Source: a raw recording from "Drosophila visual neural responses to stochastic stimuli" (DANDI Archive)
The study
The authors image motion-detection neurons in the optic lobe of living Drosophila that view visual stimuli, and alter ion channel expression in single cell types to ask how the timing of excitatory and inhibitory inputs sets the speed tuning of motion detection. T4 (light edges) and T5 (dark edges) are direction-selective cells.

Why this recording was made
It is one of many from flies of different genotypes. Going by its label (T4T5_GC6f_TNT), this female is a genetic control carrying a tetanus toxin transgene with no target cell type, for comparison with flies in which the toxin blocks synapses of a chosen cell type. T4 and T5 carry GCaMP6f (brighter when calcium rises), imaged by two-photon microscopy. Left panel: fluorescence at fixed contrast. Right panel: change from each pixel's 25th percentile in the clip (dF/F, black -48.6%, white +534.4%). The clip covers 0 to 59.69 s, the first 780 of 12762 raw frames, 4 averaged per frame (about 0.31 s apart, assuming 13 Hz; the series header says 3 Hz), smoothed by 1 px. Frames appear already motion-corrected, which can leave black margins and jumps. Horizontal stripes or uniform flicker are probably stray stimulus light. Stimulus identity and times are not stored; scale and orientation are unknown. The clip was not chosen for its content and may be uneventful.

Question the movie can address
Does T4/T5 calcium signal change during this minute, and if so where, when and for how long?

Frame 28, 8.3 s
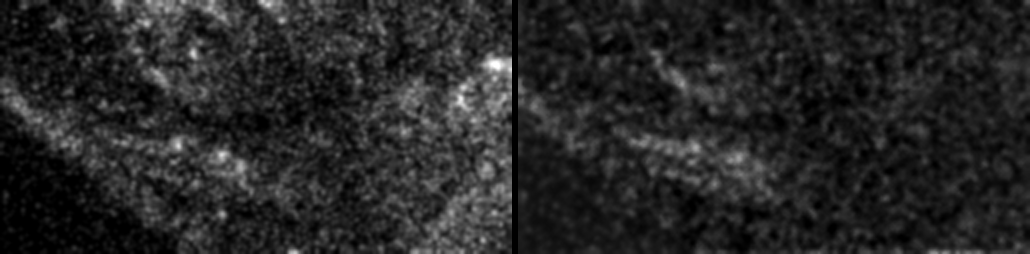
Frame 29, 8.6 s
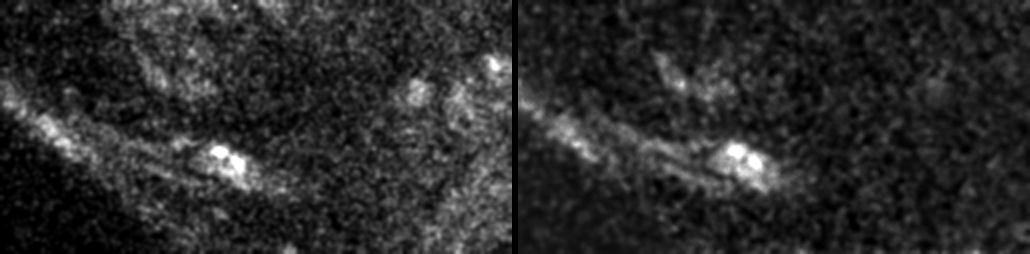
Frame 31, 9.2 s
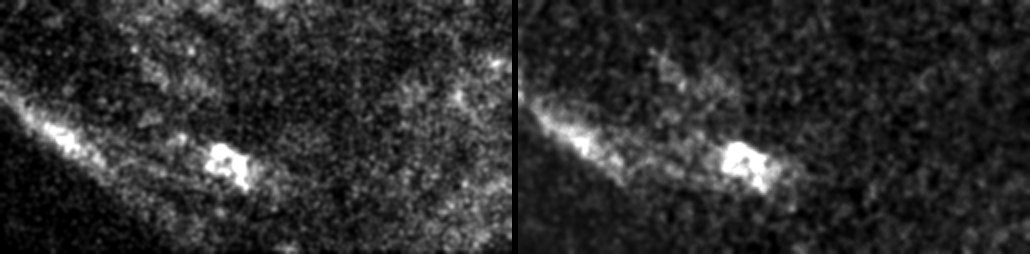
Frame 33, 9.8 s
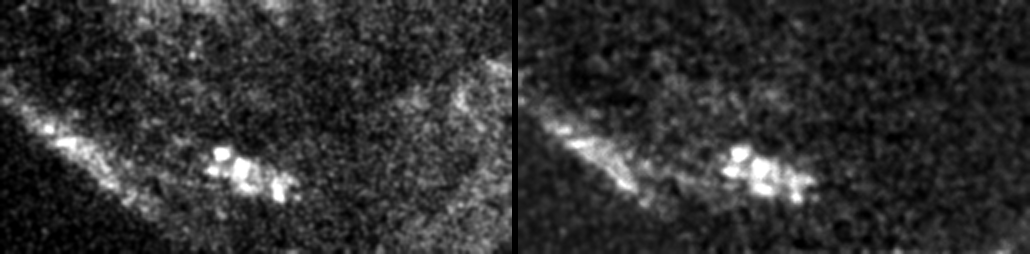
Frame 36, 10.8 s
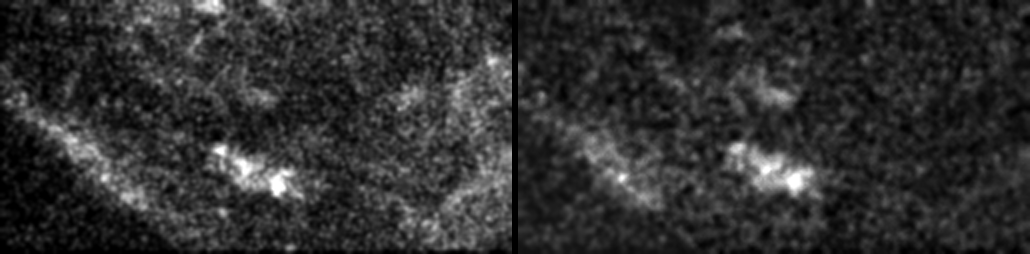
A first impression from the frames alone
The active zones trade strength between episodes: hot patch dominates 1 and 3, deeper strip strengthens in 2. Seen: at 8.6 to 10.2 s and 57.8 to 58.8 s the hot patch at the far end of the inward band reaches the top of the dF/F scale while the deeper strip stays modest. At 36.6 to 37.5 s the deeper strip condenses into intense clumps and outlasts the band, whose far end is weaker. The border strip is strong in all three. Established: T4/T5 subtypes with different preferred directions end in separate lobula plate layers. Inference: the zones may be layers with graded but different direction preferences. The notes conclude that zones answering both orders cannot be assigned opposite preferred directions; the amplitude ratio may still carry direction information that presence or absence of a response hides.

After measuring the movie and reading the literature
Two active strips swap strength between activity bursts
In one fly's motion-detecting nerve cells, a bright patch dominated two of three activity bursts and a second strip gained strength in the other burst, probably because the moving image differed, although what the fly saw was not recorded.

What could not be tested comes first. The stimulus is not stored, only one middle burst is available, and subtype-specific flies were not imaged. One test came out against the proposed meaning: the order in which activity crosses the strips does not set their ratio.

T4 and T5 cells report the direction of moving edges. In this control fly they show three bursts in a minute. The claimed exchange between two strips is real in all three: the deep strip gives 0.40, 1.21 and 0.47 of the hot patch's integrated dF/F, and 0.40, 1.00-1.16 and 0.46 in equal windows. The patch falls while the deep strip rises, so this is not one gain change. It survives shifting and halving the regions; lateral shift stays below 1 px in 95% of frames, and clipping lies mainly in the patch and hides part of the effect. In raw intensity, though, the deep strip only approaches the patch, 0.91, and its far end does not gain at all.

Stray light in the dark corner brightens every 24.6 s or so, at each burst. This suggests a repeating stimulus. In bursts 1 and 3 activity runs left to right; in the main pulse of burst 2 it runs right to left. But burst 2 opens with a weaker pulse in the same order as burst 1, and that pulse also has the high ratio, 1.06. Something else about the middle stimulus, such as orientation, speed or position, must matter, or the two groups vary by chance.

The layer reading has further trouble. Preference slides from 1.35 to 0.40 along the border strip alone, and factorisation ties border, thin processes and inner arbors into two units. The strips may be compartments of shared cell groups. Cell identity is inferred, not seen.

The exact strips cannot be identified in other flies. A looser test, whether cycle 3 resembles cycle 1 more than cycle 2, holds in 3 of 5 movies, clearly in 2 when timing is freed, and fails in 2 with jumps or margins. Pattern correlations from a check were biased by pixel choice and are withdrawn. Within the main movie, the opening windows of bursts 1 and 2 also do not differ reliably in whole pattern (r 0.61, ceiling about 0.65-0.96).

Averaging four frames cannot produce the reversal or the threefold ratio, but the one-minute excerpt limits the contrast to a single burst. Nearest published work maps direction-dependent zones and gradients in T4/T5 terminals with known stimuli (PMC8769539). The source paper could not be opened. The observation is sound, its meaning ordinary or undecided.

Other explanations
1. Position in the visual field rather than zone (40%, overlaps the main reading). For: gradient along the border. Against: at right-hand positions deepR/patchR still goes 0.70, 1.16 (main pulse), 0.61, but its first-pulse value 0.75 does not differ from burst 1, so this evidence is weak. 
2. Different speed, shape, contrast or orientation in cycle 2 (30%, overlaps). For: different rise of corner light; can also explain the same-order first pulse. 
3. T4 against T5 dendrites weighted by contrast polarity (15%). For: processes link border to two arbors. Against: both zones answer while the corner brightens and little while it dims (patch 0.24, deep 0.27 at 20-26 s; 0.16, 0.13 at 45-50 s). 
4. Trial-to-trial variation or state (15%). Only three bursts; bursts 1 and 3 agree (r 0.93). 
5. Drift, clipping, stray light (under 5%). Residual lateral shift 0.3 px median, 0.6 px 95%; clipped pixels lie mainly in the patch in bursts 1 and 3 (702 and 269, deep strip 0 and 0), understating the effect; corner subtracted. Axial motion is not directly measurable. 
6. Adaptation or bleaching (under 5%): burst 3 returns to the burst 1 pattern.

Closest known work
Nearest: PMC8769539 (passages opened): GCaMP6f in T4/T5 terminals, ON and OFF edges of known direction; tuning differs between layers and changes gradually along the plate. Same: zones and gradients of direction-dependent response. Differs: many trials, known stimuli, terminals only. PMC5047565 (passages opened): motion directions activate different sublayers of T4/T5 terminals; gratings of known direction. PMC5582866 (passages opened): four subtypes, four layers, null-direction suppression. PMC5737883 (passages opened): T4 and T5 dendrites imaged together in medulla and lobula, in one subtype; bears on the compartment rival. Left as new: nothing established; only the unexplained same-order pulse with a changed ratio in one burst.

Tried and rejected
Display artefact of the dF/F panel: no, recomputed from fluorescence. ROI placement: no, jitter test. Lateral drift: no. Clipping: real but acts against the effect. Unequal windows: no, equal windows agree. Averaging or excerpting: four-frame averaging (0.31 s) and 1 px smoothing blur timing but cannot reverse a 0.4-0.6 s order or a threefold ratio; taking the first minute leaves one middle cycle and truncates burst 3, which could make chance variation look systematic. Rule 'spatial order sets the ratio': rejected. Clean layer split: weakened. Early-window pattern in burst 2 is noisy (split-half r 0.65), so r12 0.61 there is near its ceiling and does NOT show a difference from burst 1; any-time alignment lets burst 2 match burst 3 at 0.84, against 0.93 for burst 1. Late bump of burst 1, ratio 0.72 [0.60-0.88].

